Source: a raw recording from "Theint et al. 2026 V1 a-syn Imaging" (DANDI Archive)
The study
The authors inject primary visual cortex (V1) of Thy1-jRGECO1a mice with alpha-synuclein pre-formed fibrils, which seed aggregates, or a control solution. They image the awake mice over the following months to ask how this pathology affects spontaneous and visually evoked activity.

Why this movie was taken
It is a drifting-grating session 2 months after injection; the file does not say which injection. Two-photon imaging shows upper-layer V1 of a head-fixed mouse; depth is not given. jRGECO1a brightens when neurons and their processes fire; it does not report aggregates. Left: fluorescence. Right: dF/F above each pixel's 30th percentile, 0% black to +76% white; faint flickering grain is photon noise. Gratings in one of 8 directions were shown to the opposite eye for 1 s, with 3 s of gray between; onsets and directions are not in the file. The clip is a 59.6 s excerpt, 150 frames, each averaging 4 raw frames (0.4 s), so brief events are blurred. Pixels are 1.1 µm. Frames were rigidly aligned; motion in depth remains, and bleaching is uncorrected.

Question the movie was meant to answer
Which cells or processes change in fluorescence while gratings are shown, when, and how strongly?

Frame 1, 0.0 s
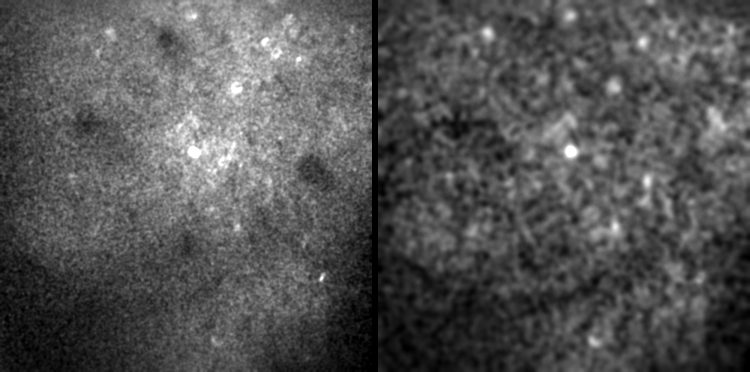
These are upper-layer neurons of mouse visual cortex, mostly excitatory cells under the Thy1 promoter, embedded in a felt of dendrites and axons (neuropil) that also carries jRGECO1a. When a cell fires, calcium enters through voltage-gated channels, binds the sensor and brightens it within tens of milliseconds; in Thy1-jRGECO1a mice the signal then halves in roughly 110-180 ms (measured in anesthetized V1, PMC6181368), so a cell bright for several frames here is probably still firing. In mouse V1, many such cells prefer particular grating directions, and many stay silent to any one stimulus. The experiment asks whether seeded alpha-synuclein changes this firing, though this animal's injection is unknown.

The clip opens with the network strongly active. Neuropil dF/F is raised across nearly the whole field, by about 22% in the typical spot, which suggests widespread synaptic drive. One compact, soma-sized body near the centre is at the top of the scale, so it is probably a neuron in, or just past, a burst of spikes, and several smaller bodies, including one higher up beneath a ring-shaped cell, are raised by 50-60%. The small bright body toward the lower right stands out much less in dF/F than in fluorescence, so its brightness is mostly resting, possibly sensor accumulated in lysosomes, as reported for these mice (PMC6181368). The dark patches are probably blood vessels. Whether a grating is on cannot be told.

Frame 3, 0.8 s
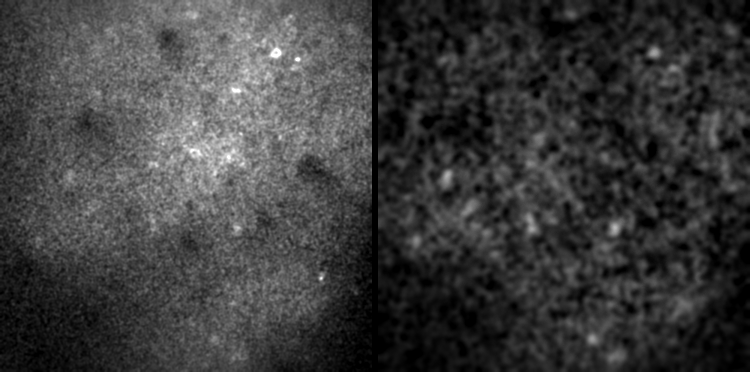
The widespread drive ends within a second: neuropil dF/F is almost unchanged at 0.4 s (about 21%), then halves by 0.8 s. The central cell falls from the top of the scale to near background in two steps, and the cell beneath the ring-shaped cell goes from over 50% to under 20% by 0.8 s. Calcium clearance and sensor unbinding after firing stops are fast enough to do this within one or two frames.

The brain also moves a little in depth. The central body breaks into an irregular outline, the cell beneath the ring flattens into a bar, the ring-shaped cell brightens and sharpens, and small, constantly bright spots nearby are blurred at 0.0-0.4 s but sharper by 0.8 s. Focus therefore improves while the signal falls, so loss of focus is a poor explanation for the fall itself. Not everything falls together: a spot near the lower edge peaks at 0.4 s, while one at left brightens then and is weaker but still raised at 0.8 s. This could be independent firing, but cannot be tied to a grating.

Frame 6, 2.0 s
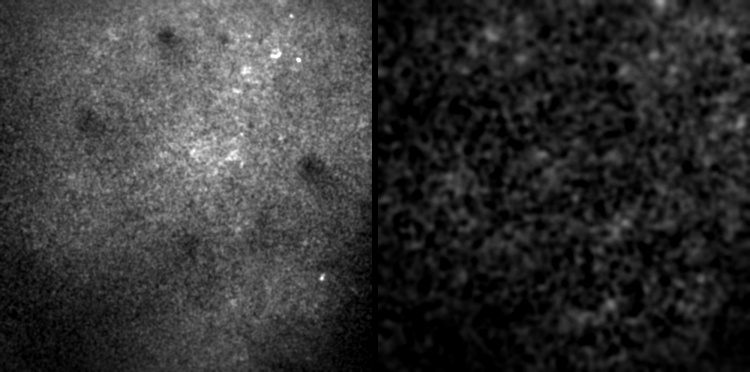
The local network stays quiet through this interval: neuropil dF/F falls further, nears its floor at 1.2 s, and recovers only slightly by 2.0 s. That fits shared synaptic drive having faded, but movement in depth could still lower the signal. No group of cells brightens together, so there is no clear grating response, and 1.2 s is short enough to lie wholly within a gray period.

The left spot seen earlier is raised at 0.8 s, nearly gone at 1.2 s, bright again at 1.6 s and faint by 2.0 s. A neuron firing twice could do this, yet such quick loss and return also suits a small structure slipping out of and back into focus. A spot near the upper edge appears at 1.6 s and weakens by 2.0 s, a possible brief, isolated discharge.

By 2.0 s, a cluster below the ring-shaped cell and the central bodies look bright with little dF/F, so this is mostly resting sensor fluorescence, perhaps as the usual plane returns.

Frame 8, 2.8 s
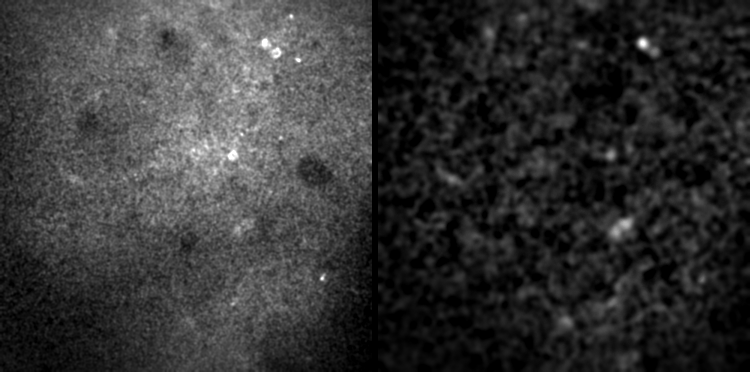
Several scattered neurons probably fire within the same 0.4 s, the first such group since the opening activity. At 2.4 s a body to the right among the central cells, a neighbour touching the ring-shaped cell, a body near the right edge and one below centre all reach or approach the top of the dF/F scale, while typical neuropil rises only from about 7 to 9%. A few cells are therefore active without the field-wide drive seen at the start. Spontaneous co-activity could do this, as could visual drive limited to similarly tuned cells.

They then diverge. By 2.8 s the central body stays round and compact but its dF/F falls to about half, as expected when calcium clears after a burst. The right-edge body falls to a third, the ring cell's neighbour stays bright, and the lower one dims into two lobes, perhaps adjacent cells. A weak, elongated streak at left may be a dendrite.

Small, constantly bright spots near these cells keep their contrast throughout, so depth motion is minor here and the different fates of the cells are mostly their own.

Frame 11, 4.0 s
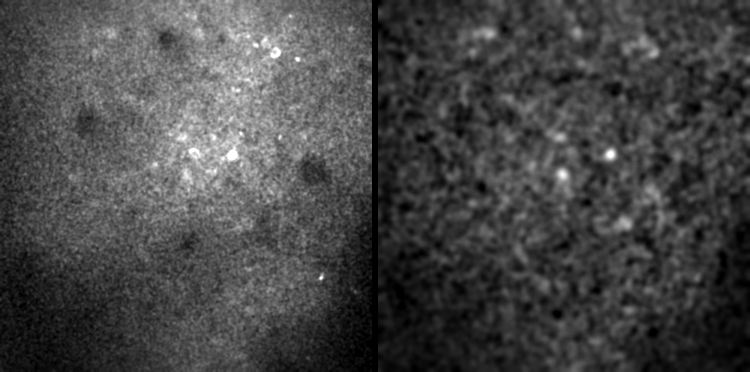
Local input to this patch of cortex probably picks up after another lull. Neuropil dF/F sinks almost to its floor at 3.2 s, then rises across most of the field to about 12% at 3.6 s and 16% at 4.0 s. Shared synaptic drive could do this, whether from a grating or an arousal change. The gap since the raised neuropil at 0-0.4 s is close to the 4 s grating cycle, but one repeat proves little.

The central body that fired at 2.4 s loses its signal at 3.2 s, then is near the top of the scale at 3.6 and 4.0 s. A neighbour to its lower left is moderately raised at 3.6 s and strongly only at 4.0 s, perhaps firing more as the drive grows. The cell beneath the ring-shaped cell, active at the start, stays silent this time.

Small, constantly bright spots barely dim at 3.2 s, so the body's loss of signal there is probably a real end of firing. The same spots sharpen by 3.6-4.0 s as nearby rings appear with little dF/F, so refocusing may add a little to the new rise.

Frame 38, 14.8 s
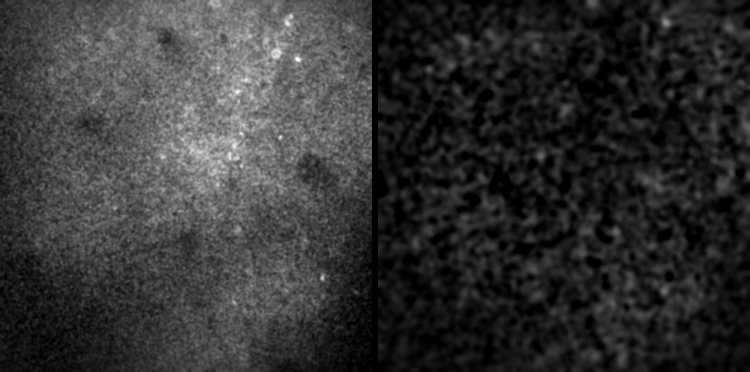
The shared drive returns twice, and each time a small, partly different set of neurons fires. Neuropil dF/F collapses to its floor by 4.8 s, rises to about 13% around 7.6-8.0 s, is silent again by 8.8 s, and rises to 13% at 11.6 s, this time mainly in the upper half. In the 8 s episode the ring-shaped cell's companion peaks at 8.0 s, then at 8.4 s a neuron below the ring-shaped cell and a central body take over. At 11.6 s the same neuron below the ring reaches the top of the scale with a short streak that may be a dendrite, and a second central body, probably a different cell from the one at 8.4 s, joins strongly by 12.0 s.

Firing is not confined to these episodes: the ring cell's companion is strongly raised at 5.6-6.0 s, and a body below centre at 6.4 s, with little neuropil signal.

After 12.0 s the second central body fades while the neuron below the ring stays bright to 12.4 s and drops by 12.8 s, opening into a ring. Small, constantly bright spots stay sharp, so this is probably calcium clearing from a cell whose nucleus excludes the sensor. Rises near 0, 4, 8 and 11.6 s follow the 4 s grating cycle closely, which favours stimulus locking.

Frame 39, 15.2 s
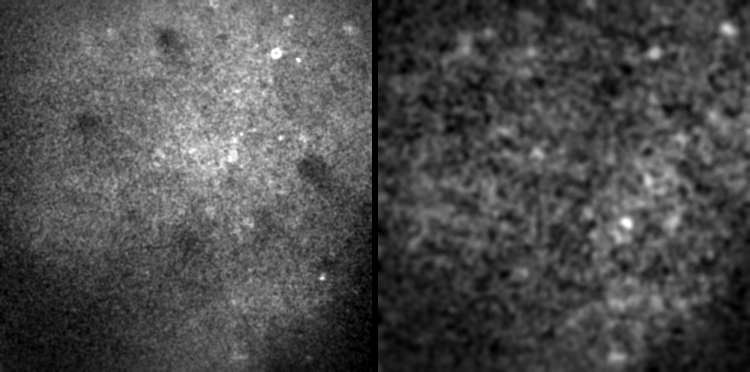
The quiet ends abruptly, probably because shared synaptic drive returns to this patch of cortex. Neuropil dF/F rises from about 7 to 18% across most of the field within 0.4 s, the largest such step so far. One small body below and to the right of the central cells reaches the top of the scale, so it probably fired a burst. Bodies near the upper right corner and beside the right-hand vessel rise to more than 50%, a spot near the lower edge rises less, and the neuron below the ring-shaped cell that fired in the last two episodes is not yet active.

The ring-shaped cell also brightens, by about 50%. It sharpens at the same time, as do some small, constantly bright spots, so part of its rise may be refocusing; the central bodies regain outlines with much smaller dF/F.

The rise comes 3.6 s after the one at 11.6 s and follows others near 4 and 8 s. That regularity fits stimulus locking, although grating-evoked arousal or movement could follow the same rhythm.

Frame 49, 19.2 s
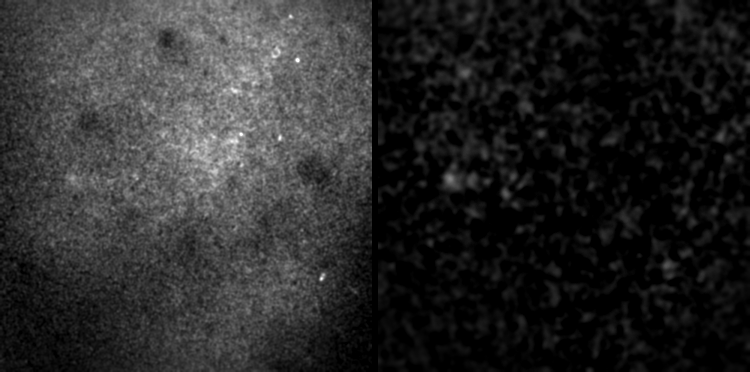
The shared drive lasts about a second, then fades, leaving brief, scattered activity. Neuropil dF/F stays near 14% at 15.6 and 16.0 s, halves at 16.4 s and is near its floor by 16.8 s. The small body below and right of the central cells remains bright at 16.0 s and dims with the neuropil. The neuron below the ring-shaped cell, probably the one active at 8.4 and 12.0 s, joins late: it is strongly raised at 16.0 and 16.4 s, then loses its signal by 17.2 s. It flattens into a small cap as it dims, but small, constantly bright spots sharpen rather than fade over these frames, so the loss is probably the end of its firing rather than loss of focus.

With neuropil still low, one body left of centre and another above the right-hand vessel brighten at 18.0 s; only the latter persists, weaker, at 18.4 s. A left-side body is moderately raised at 18.8-19.2 s. These may be isolated discharges.

The neuron's recurrence near 8.4, 12 and 16 s fits grating locking. Neuropil is still low at 19.2 s, 4 s after the last onset, but earlier onsets varied by about 0.4 s, so this does not yet count as a missed cycle.

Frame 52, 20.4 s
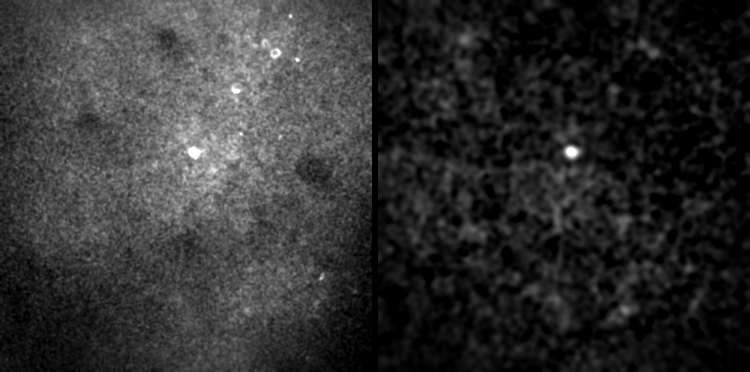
A neuron among the central bodies probably fires a strong burst as shared synaptic drive returns. Neuropil dF/F rises first, at 19.6 s, mainly in the central and lower field, and spreads more widely at 20.0 s, but only to about 8%, weaker than the earlier rises. The central body then jumps to the top of the dF/F scale and is still there at 20.4 s, when the neuropil has partly faded, mostly in the upper half. A touching neighbour is moderately raised only at 20.0 s, so it probably fired less. The neuron below the ring-shaped cell, strong in the three episodes before, rises to only about 25%, so its response varies from one episode to the next.

The ring-shaped cell and the cluster below it sharpen slightly. Yet they gain little dF/F, and the central bodies regained outlines at 15.2 s without a comparable rise, so refocusing alone is an unlikely cause.

This rise comes 4.4 s after the last and about 16 s after the one at 3.6 s, close to whole grating cycles, which supports stimulus locking.

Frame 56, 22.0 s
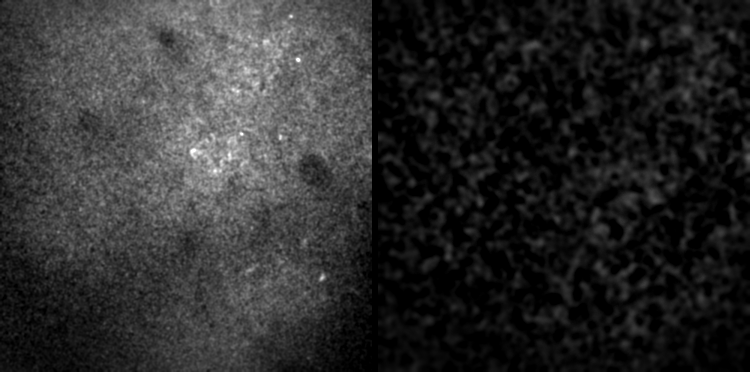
The neuron's burst and the shared drive around it have both ended. The central body falls from the top of the dF/F scale to about 30% by 20.8 s and to background by 21.2 s, while neuropil dF/F drops to its floor. Calcium clearance after firing stops fits this sequence and speed. The ring-shaped cell loses its outline over the same frames and the cluster below it fades, yet small, constantly bright spots among them lose little contrast, so most of this is probably a real fall in calcium rather than tissue leaving focus. A small bright part of the central body is still visible at 22.0 s with little dF/F, which also supports a real end to the burst. The field is now dimmer than in the usual quiet between episodes, perhaps because inhibition briefly silences background firing; that is a guess.

At 22.0 s the neuropil rises weakly, to about 3%, across most of the field, and no cell body stands out. Weak network input is one explanation. It comes only 2.4 s after the last rise began, so it is not the next grating onset in the suspected rhythm.

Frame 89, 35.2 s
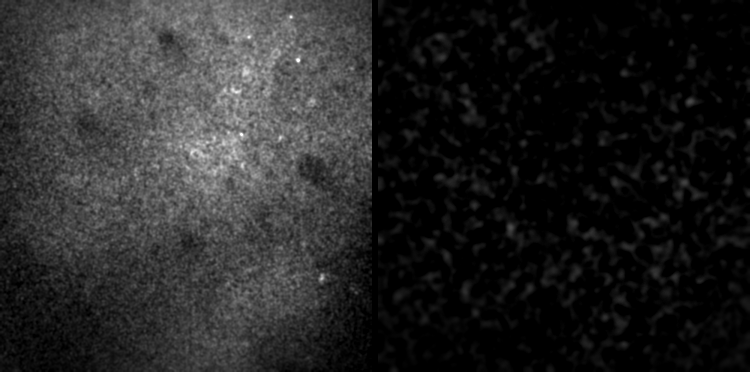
Shared synaptic drive returns three more times, and the neuron in the cluster below the ring-shaped cell fires with each. Neuropil dF/F rises to about 11% at 23.6-24.4 s and to about 7% at 27.6 and 31.6 s. In the first episode this neuron reaches about 58% by 24.4 s, but an adjacent neuron is brighter, with two central bodies and a dendrite-like streak also raised. In the second, the cluster neuron is at the top of the scale at 28.0-28.4 s, with the same two central bodies strongly raised at 28.4 s. In the third it stays at the top from 31.6 to 32.4 s; three fainter bodies are clear by 32.0 s and another central structure at 32.8 s, so recruitment is staggered.

The neuron dims at 32.8 s, is brighter again at 33.2 s with neuropil at its floor, and is weak by 33.6 s. Small, constantly bright spots keep their contrast throughout, so a second burst is the best explanation.

Other activity falls between episodes: the ring cell's companion at 22.4 s and a body just above the cluster near 30.4-31.2 s. The 4 s spacing strengthens the stimulus-locked reading. A weaker neuropil rise at 34.0-34.4 s, faded by 35.2 s, is off that rhythm, like the one at 22.0 s.

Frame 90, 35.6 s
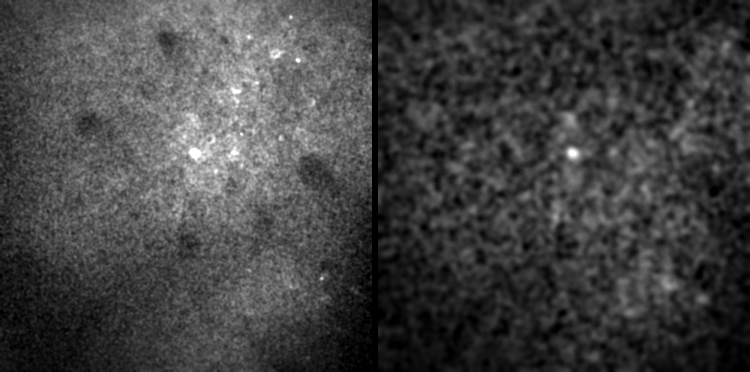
Shared synaptic drive probably returns to this patch of cortex, and one central neuron fires strongly with it. Within 0.4 s, neuropil dF/F rises from its floor to about 13% across most of the field, while that compact body goes from background to the top of the scale. A body just above it, a short streak that may be a dendrite, and a few patches toward the lower right rise only weakly, and the neuron in the cluster below the ring-shaped cell is only at about 23%, so strong recruitment appears limited to one cell so far.

The ring-shaped cell reappears and the central bodies sharpen. These gain little dF/F, however, and the active neuron already showed a faint ring outline at 35.2 s. Small, constantly bright spots hardly change contrast across the step, so refocusing is an unlikely cause of either the cell's jump or the neuropil rise.

This neuropil rise comes 4.0 s after the one at 31.6 s, further supporting stimulus locking.

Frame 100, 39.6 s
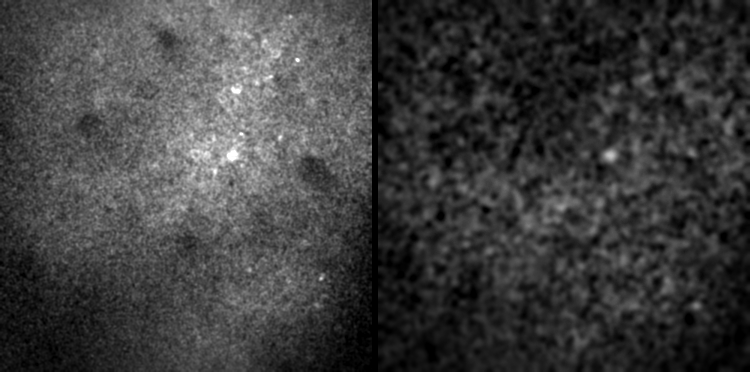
A second neuron joins the first, both stop together, and by 39.6 s shared drive probably returns with a different neuron active. At 36.0 s the neuron in the cluster below the ring-shaped cell reaches the top of the dF/F scale beside the still-bright central neuron, and both remain strong at 36.4 s while neuropil fades. Two structures, one touching the ring-shaped cell and one above the right-hand vessel, rise less. By 36.8 s both neurons are weak and ring-like and neuropil is at its floor. Small, constantly bright spots keep their contrast, and calcium signals in these mice can halve in under 0.2 s (PMC6181368), so a shared end of firing explains the fall without depth motion. The cluster neuron then brightens again at 37.2 s with neuropil silent, probably a short second burst like the one at 33.2 s. Weak, scattered signal at 38.4 s fades by 38.8 s.

At 39.6 s neuropil is raised to about 11% across most of the field, and a central body to the right of the earlier neuron is strongly raised. The earlier neuron's area shows outlines but little dF/F. Different direction preferences could explain the switch, but the directions are unknown. Neuropil rises at 31.6, 35.6 and 39.6 s match successive grating cycles.

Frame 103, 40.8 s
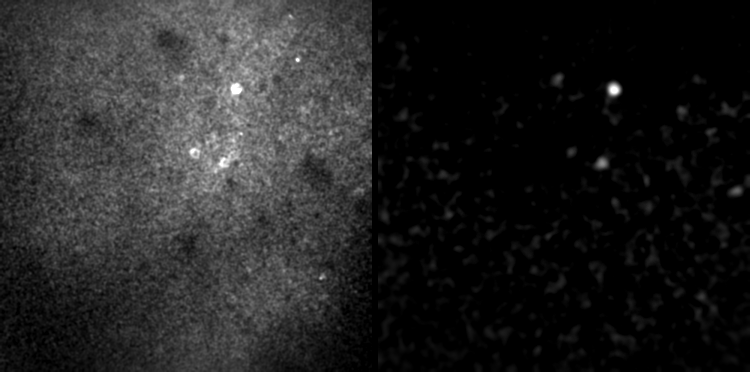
One neuron in the cluster below the ring-shaped cell fires strongly and outlasts the shared drive. It reaches the top of the dF/F scale at 40.0 s, while neuropil is still raised, and remains near it at 40.8 s, when neuropil is at its floor. Because the sensor's decay in these mice is fast, it is probably still firing well after the shared input has faded. It is probably the cell that was active near 8, 12, 16, 24, 28, 32 and 36 s; that recurrence, close to multiples of 4 s, strongly favours grating locking.

Other cells respond more briefly and in sequence. The central body active at 39.6 s is dimmer at 40.0 s and has lost most of its signal by 40.4 s, as a body beside the ring-shaped cell brightens for just the 40.0 s frame. Two other central bodies are already raised at 40.0 s, peak at 40.4 s and dim by 40.8 s. These two keep their outlines as they dim, and small, constantly bright spots nearby stay visible, so calcium clearance explains the changes better than loss of focus.

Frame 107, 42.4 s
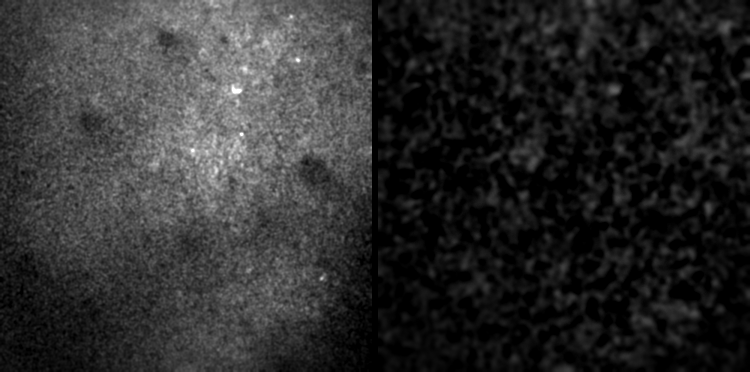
The neuron in the cluster below the ring-shaped cell winds down slowly after the shared drive. Its dF/F falls from near the top of the scale to about 37% at 41.2 s, holds there at 41.6 s and reaches background at 42.0 s. A signal that halves in under 0.2 s once firing stops, as reported for these mice (PMC6181368), could not hold a plateau for two frames, so the cell probably keeps firing at a lower rate before it stops. As it dims it shrinks from a round body to a flattened cap, much as it did after earlier bursts, so the cap is probably its resting appearance. A faint signal returns at 42.4 s. The central bodies lose their outlines by 41.6 s, and the small, constantly bright spots are slightly weaker, so a little focus may have been lost and the silence of those bodies is uncertain.

Neuropil stays at its floor from 40.8 to 42.0 s, then climbs to a weak, widespread rise at 42.4 s without any cell body firing strongly. This comes 2.8 s after the 39.6 s rise, much like those near 22.0 and 34.4 s. I called those off-rhythm, but their similar lag hints at a late phase of the same cycle, either network rebound or recurring movement.

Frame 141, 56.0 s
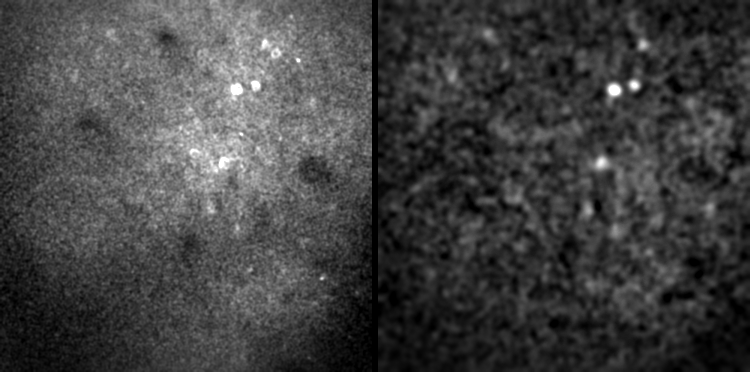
The rhythm of shared drive continues through four more cycles, and a few neurons fire hard with most of them. At 44.0 s neuropil dF/F rises to about 12% with the neuron in the cluster below the ring-shaped cell and a central body both at the top of the scale; the cluster neuron stays there to 44.8 s. At 48.0 s neuropil reaches about 14% and the cluster neuron 70%, with several bodies in the lower half raised by 35-45%. The next cycle nearly fails: neuropil reaches only about 3% around 51.6 s, and the cluster neuron is the main responder, at about 50% for the single frame at 52.0 s. The field is nearly silent at 52.8 s, with a weak neuropil signal around 54 s that again fits a late phase of the cycle.

At 55.6 s neuropil rises across most of the field, and it climbs to about 13% by 56.0 s. The cluster neuron and an adjacent neuron brighten with it, while a central body is strongly raised only at 56.0 s, so recruitment is again staggered. Small, constantly bright spots dim slightly instead of sharpening, so refocusing does not explain these jumps. The 55.6 s rise falls four grating cycles after 39.6 s, further supporting stimulus locking.

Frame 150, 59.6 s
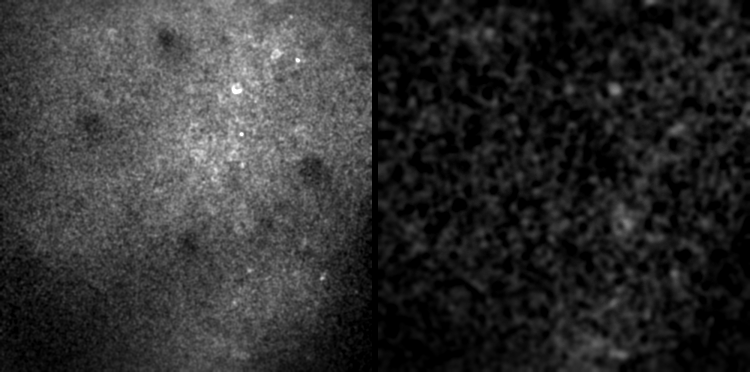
The strong shared drive ends quickly, one neuron then fires alone, and weaker drive probably returns by 59.6 s. Neuropil dF/F drops to about 4% at 56.4 s and to its floor by 56.8 s. The pair below the ring-shaped cell and the central body fall with it, the cluster neuron last. Small, constantly bright spots are no weaker than at 56.0 s, so the fall is probably the end of firing and calcium clearance rather than loss of focus.

At 57.6 s the recurrently active cluster cell jumps to the top of the scale, with only slight neuropil activity, and is back at background by 58.4 s. This burst comes 2 s after the 55.6 s rise, so this cell does not fire only on the suspected grating rhythm, though it also fired a second time about 1.6 s after the rises at 31.6 and 35.6 s. It is a small cap before and after, while the ring-shaped cell stays visible, which supports the cap as its resting appearance.

Two small structures near the lower edge brighten at 59.2 s. By 59.6 s, 4.0 s after the last strong rise, neuropil rises modestly, to about 5%, and the cluster cell and a body below centre are moderately raised, which again fits stimulus locking. The central bodies remain poorly outlined, so their silence is uncertain.

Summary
Upper-layer V1 neurons fire when synaptic drive depolarizes them; calcium enters and brightens jRGECO1a, while the neuropil reports pooled dendrites and axons. Here, quiet periods alternate with brief, field-wide rises in neuropil dF/F every 4.0 s, peaking near 0, 4.0, 8.0, 11.6, 15.2, 20.0, 24.0, 27.6, 31.6, 35.6, 39.6, 44.0, 48.0, 51.6, 56.0 and, as the clip ends, 59.6 s. Each lasts about a second. Only a few cells fire strongly with each rise, and the partners change: one central body at 20.0-20.4 and 35.6-36.4 s, another at 39.6 s, a third at 12, 44 and 56 s.

One neuron in the cluster below the ring-shaped cell exceeds 50% dF/F in 13 of the 15 complete cycles, including the first; it is silent near 4 s and weak near 20 s. The sensor's fast decay in Thy1-jRGECO1a mice (half-decay 110-180 ms, anesthetized, PMC6181368) explains sudden losses without movement, and suggests that signals lasting a second or more mean continued firing. Small, constantly bright spots keep the same average contrast during rises and dips, so depth motion, though real at some moments, such as the opening frames, does not produce the rhythm.

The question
Largely answered for timing. Typical neuropil rises 7-22% in most cycles and only 3% near 51.6 s, while selected cell bodies rise much further, several to or beyond the +76% display limit. The 4.0 s rhythm accounts for about half of the variation in whole-field brightness. It also appears in grating clips from two other mice, but is weak or absent in black-screen clips, including two from this mouse recorded months later. The rise scales with local tissue brightness, so it is not simply screen light added to the image. Stimulus locking is therefore very likely, and I was too hesitant early on. Reliable neuropil responses to gratings alongside more variable cell responses are known from mouse V1 (PMC5519560). Without stimulus times or directions, latency and tuning cannot be measured, and grating-evoked arousal or running could contribute. Nothing here shows an effect of alpha-synuclein.

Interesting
1. The cluster neuron responds on most cycles, with varying strength. Fifteen gratings probably include several of the 8 directions, so it may be broadly tuned, with direction or arousal setting its amplitude. The recurrence is clear; the tuning is a guess. Aligning many trials to direction, pupil and running would test it.

2. The same neuron brightens again at 33.2, 37.2 and 57.6 s, about 1.6-2 s after neuropil begins to rise. Separately, the field often falls below its usual quiet level about a second after a rise, and weak neuropil activity follows at 2.4-2.8 s (22.0, 34.4, 42.4 s). A response to grating offset, or inhibition followed by network rebound, could explain these. My confidence is low to moderate. Changing the grating duration would show whether the later events follow offset.

3. Several compact spots stay bright with little dF/F, such as the one toward the lower right. They may be sensor in lysosomes, which jRGECO1a is known to form (PMC4846379), or autofluorescent lipofuscin; this is uncertain. Lysosomal staining and emission spectra, compared between injection groups, would distinguish these and show any link to pathology.

